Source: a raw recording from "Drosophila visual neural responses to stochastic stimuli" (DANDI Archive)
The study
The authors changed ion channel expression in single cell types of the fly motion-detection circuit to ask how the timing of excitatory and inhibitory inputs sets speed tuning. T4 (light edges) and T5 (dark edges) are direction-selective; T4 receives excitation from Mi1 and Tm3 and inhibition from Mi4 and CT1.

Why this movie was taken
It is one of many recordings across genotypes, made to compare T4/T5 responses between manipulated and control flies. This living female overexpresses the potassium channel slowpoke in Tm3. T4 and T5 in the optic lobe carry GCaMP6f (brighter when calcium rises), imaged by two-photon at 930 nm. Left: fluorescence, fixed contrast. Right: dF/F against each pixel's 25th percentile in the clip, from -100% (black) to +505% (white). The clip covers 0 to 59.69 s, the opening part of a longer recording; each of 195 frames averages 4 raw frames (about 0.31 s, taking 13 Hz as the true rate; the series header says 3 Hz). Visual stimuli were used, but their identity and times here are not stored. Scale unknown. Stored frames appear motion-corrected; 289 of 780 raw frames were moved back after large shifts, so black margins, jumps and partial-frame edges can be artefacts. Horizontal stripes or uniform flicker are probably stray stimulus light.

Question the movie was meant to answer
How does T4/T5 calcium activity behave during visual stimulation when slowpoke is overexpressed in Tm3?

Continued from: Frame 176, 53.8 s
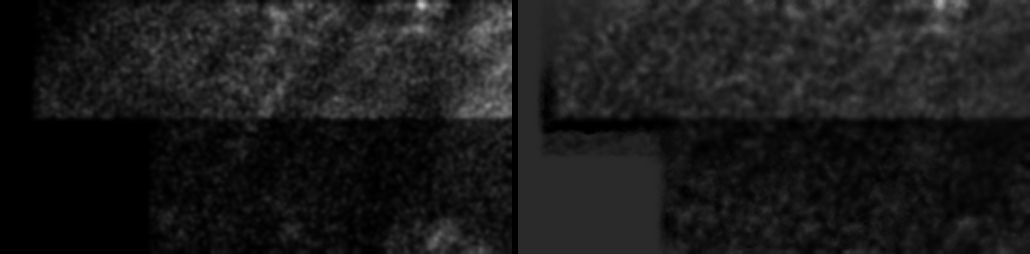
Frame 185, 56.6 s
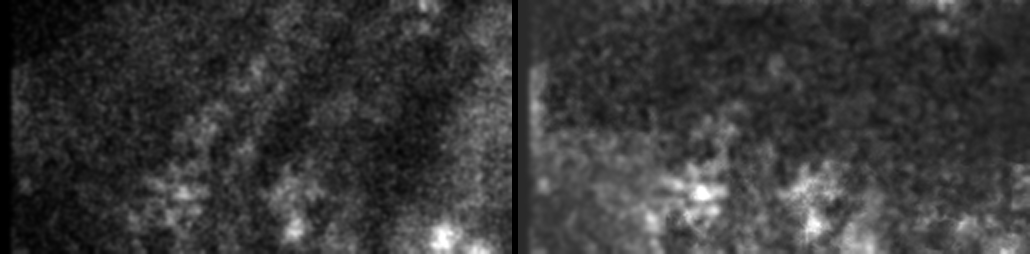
T4/T5 neurites enter another strong local calcium response, the clearest since the central-strand site of 37.2 s. With the lower neuropil back in view, two low spots are modest and steady from 55.4 to 55.7 s, probably the same two that looked like standing structure at 53.5 s. At 56.0 s the group farther from the bright band brightens, and it has spread by 56.3 s, when the second spot also begins to brighten and a weaker patch appears between it and the large clump. By 56.6 s the second spot has grown into a branching cluster, and signal has reached the strand above the first group. The clump and dark gap hold their places, so calcium rising in neighbouring terminals is likelier than sideways shift, though a small depth change could contribute. Activity thus starts low in both groups and begins to extend up the strands, as at 8 s, which fits contrast entering the same part of the retinotopic map. Its direction in the fly's visual field is unknown.

The high spot flagged at 53.8 s persists without strengthening, favouring standing structure or sustained calcium over a brief response. Slowpoke's effect on timing remains untested.

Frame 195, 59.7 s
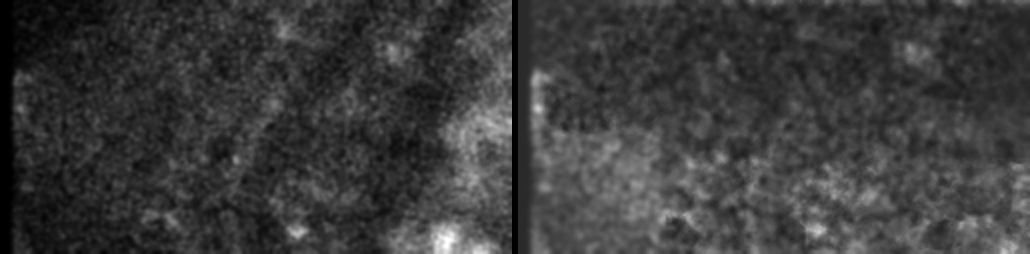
T4/T5 calcium activity sweeps up both groups of strands, then collapses toward rest within about 1.5 s. By 57.2 s the group farther from the bright band is fading as signal reaches the upper end of its strands, where a compact spot is brightest at 57.5 to 58.2 s. The second group intensifies at 57.2 s and extends partway up the gap-side strand by 57.5 s, staying bright to 58.2 s, when a small cluster low on the central strand joins it. This low-to-high order repeats that of the 8 s response and fits contrast moving across the retinotopic map. Most sites have dimmed sharply by 58.8 s and only remnants remain at 59.1 s. The large clump stays bright, so falling calcium probably dominates, but neurites far from the band sharpen at 58.2 s, so focus changes may exaggerate both peak and loss.

The middle of the neuropil band rises through this round, to about half above its 55.4 s level at the end, so its neurites may respond too, or lie in better focus. The low spot persisting at 59.7 s supports standing structure there; a newly distinct high spot near the band is uncertain.

Across the clip, T4/T5 respond in brief local bouts despite extra Tm3 slowpoke, whose effect on timing cannot be judged without stimulus times and controls.

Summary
T4 and T5 compute local motion direction by comparing the timing of their inputs. Extra slowpoke should make Tm3 repolarize sooner and probably shorten its excitation of T4, while T5 lacks that direct input. In this movie, GCaMP6f reports T4/T5 calcium as brief bouts in small groups of neurites against a weak resting signal, and in several bouts the active zone travels along the strands. Probable brief responses at 1.2 to 2.2 s are followed by rest. The first strong bout begins at 8.0 s low in the neuropil and moves up the strands until 10.8 s. A larger one runs from 11.7 to 13.8 s. After a lull to about 20 s and weak signals, a bright cluster appears at 24.6 s and sweeps up the strand farthest from the bright band by 26 s. From 32.3 s another bout lights a low group, then runs down the central strand by 34.8 s; one site there re-brightens to a peak at 37.2 s and is almost gone by 39.7 s. Small responses follow at 42.5 and 48.9 to 49.5 s. A strong bout from 56.0 s again sweeps upward and leaves remnants by 59.1 s. The large clump stays bright throughout, while parts of the neuropil band rise by about half around 12 s and by the end of the last bout.

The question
Partly. With slowpoke overexpressed in Tm3, the T4/T5 population still produces strong, local, repeated calcium responses that rise and fade within about one to a few seconds. The best evidence is at 8.0 to 9.2, 24.6 to 26.2, 32.3 to 34.8 and 56.0 to 59.1 s, when landmarks stay recognizable as individual sites change. They are probably visually driven. In clips of five other flies from the study, background glow, probably stray stimulus light, rises at about 8 to 13 s and 32 to 37.5 s and again from about 56 s, and falls at about 21 to 27 s and 44.5 to 50.5 s. The bouts here at 8, 32 and 56 s begin close to those rises, and those at 24.6 and 49 s lie within the falls. If this fly saw the same sequence, the first three may be mainly T4 and the other two mainly T5, but that is a guess. The movie does not show whether slowpoke changed response timing, size or speed tuning: exact stimulus times and matched controls are missing, T4 and T5 are not separable, and GCaMP6f's decay slows the visible fall. Depth changes and missing image area also hide some onsets and decays.

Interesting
First, activity travels along the strands: upward at 8 to 10.8, 24.6 to 26 and 56 to 58.2 s, but downward on the central and gap-side strands at 32.9 to 34.8 s. Terminals in the lobula plate form a topographic map [PMC5047565], so this probably reflects edges crossing the visual field. I am confident of the order in the tissue but not of the visual direction. Mapping receptive fields and aligning responses to the stimulus would settle it.

Second, bouts alternate with lulls, notably 15.4 to 20.3 s and much of 39.7 to 48 s. In the other flies the glow is steadily high for most of the first lull and the early part of the second, so unchanging light, which gives motion detectors nothing to report, is the simplest explanation. Behavioural state could also change the gain, and the view was often cropped in the second lull. Stimulus logs and tracked behaviour would test this.

Third, the large clump stays bright with little convincing activity of its own, while a patch high in the band slowly more than doubles from 35.4 to 39 s and fades by 43 s. The clump may be dense neurites or cells with high resting calcium, and the patch focus drift or sustained calcium; both identities are guesses. A calcium-insensitive co-label and a depth stack would distinguish these.

